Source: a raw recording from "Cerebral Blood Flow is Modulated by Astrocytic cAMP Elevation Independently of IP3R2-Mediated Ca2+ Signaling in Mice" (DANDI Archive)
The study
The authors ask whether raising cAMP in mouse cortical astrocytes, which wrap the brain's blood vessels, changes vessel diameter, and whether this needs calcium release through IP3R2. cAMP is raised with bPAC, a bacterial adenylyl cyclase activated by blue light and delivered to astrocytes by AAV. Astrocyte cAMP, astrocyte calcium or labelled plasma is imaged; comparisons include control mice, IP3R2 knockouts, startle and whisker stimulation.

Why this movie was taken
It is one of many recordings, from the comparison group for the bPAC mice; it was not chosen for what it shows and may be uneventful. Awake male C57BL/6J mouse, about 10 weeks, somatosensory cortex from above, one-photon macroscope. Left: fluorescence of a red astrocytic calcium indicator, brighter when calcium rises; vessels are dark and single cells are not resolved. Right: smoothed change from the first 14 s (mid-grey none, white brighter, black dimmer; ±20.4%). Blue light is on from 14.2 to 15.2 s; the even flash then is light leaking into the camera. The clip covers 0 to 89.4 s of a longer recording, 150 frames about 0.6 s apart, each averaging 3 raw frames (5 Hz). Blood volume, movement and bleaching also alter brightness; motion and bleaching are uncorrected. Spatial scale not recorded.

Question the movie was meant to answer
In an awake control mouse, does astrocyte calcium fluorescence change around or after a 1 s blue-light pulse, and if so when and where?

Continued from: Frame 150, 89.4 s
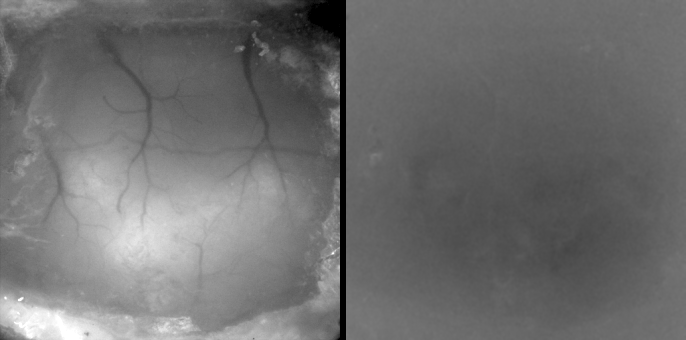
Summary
Astrocytes cover the cortex and wrap its vessels, and their indicator pools calcium over many cells. In other work, noradrenaline released during arousal drives calcium release in astrocytes, largely through IP3R2 [PMC12293227], and pumps then clear it.

The network started about 10% high and fell below its average by 5 s, probably the tail of an earlier rise. It began recovering, with a small movement of the brain, about 1 s before blue light came on at 14.2 s. A widespread gain crested near 10% above average at 16.2–16.8 s, after the light was off, and was gone by 21.6 s. Two larger rises followed without light: one began near 28 s and crested at about 17% (32.4–33.6 s), the other built from about 65 s to 15% at 71.4 s. Both led on the left by 0.3–0.6 s, lasted longer in the lower right, fell steeply, undershot (43–45 s and 80–84 s) and partly recovered. Their near-synchrony fits a broadcast signal, probably spontaneous arousal: two other awake control mice show similar light-independent rises, and this mouse under anaesthesia shows none. Blood volume probably contributed, and bleaching perhaps 3% by the end, but no vessel measurably changed calibre.

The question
Partly answered. Fluorescence does change around the pulse: it climbs about 3% before the light, is 8% above average at 15.6 s (strongest in the upper left), crests at 16.2–16.8 s, later in the lower right, and is below average by 21.6 s. It is probably calcium, since it keeps growing after lights-off and looks like the later rises. Direct brightening of the indicator by blue light is unlikely to be large, because two other control mice given the pulse gain little more than 1% or nothing. Whether light caused it is not answered. The rise began first, with the same small brain shift seen at 30.0 and 70.2 s; yet a second trial in this mouse also rises after its pulse, so a response to seeing the light is possible. The largest changes come about 17–18 s and 56 s after lights-off and are probably spontaneous. Repeated trials with sham pulses are needed.

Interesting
1. The rises repeat the same map and regional order, including the one around the pulse. Stable differences in noradrenergic input, IP3R2 release, clearance or indicator expression could set it. I am confident of the repeat, not its cause. Test: longer recordings with pupil tracking and a noradrenaline sensor, in IP3R2 knockouts too.

2. A ring around the mottled left patch stays bright after each large crest (34.2–35.4 and 72.0–72.6 s), while its centre responds less. The centre flared in the blue flash, so overlying reflective material probably dilutes its signal; the ring may express more indicator or clear more slowly, and its clipped peak cannot say which. Test: two-photon imaging of single cells, then GFAP staining.

3. Large vessels pale relative to tissue while the signal climbs (28.8, 48.6, 66.0 s) and darken while it falls (1.8, 17.4, 34.8, 72.6 s). The darkening comes without a brain shift, so sideways movement does not explain it. Constriction then dilation is possible, but so is focus, or signal over vessels leading the tissue slightly. Confidence in the pattern is fair, in the cause low. Test: labelled plasma for diameter, with a calcium-insensitive reference.

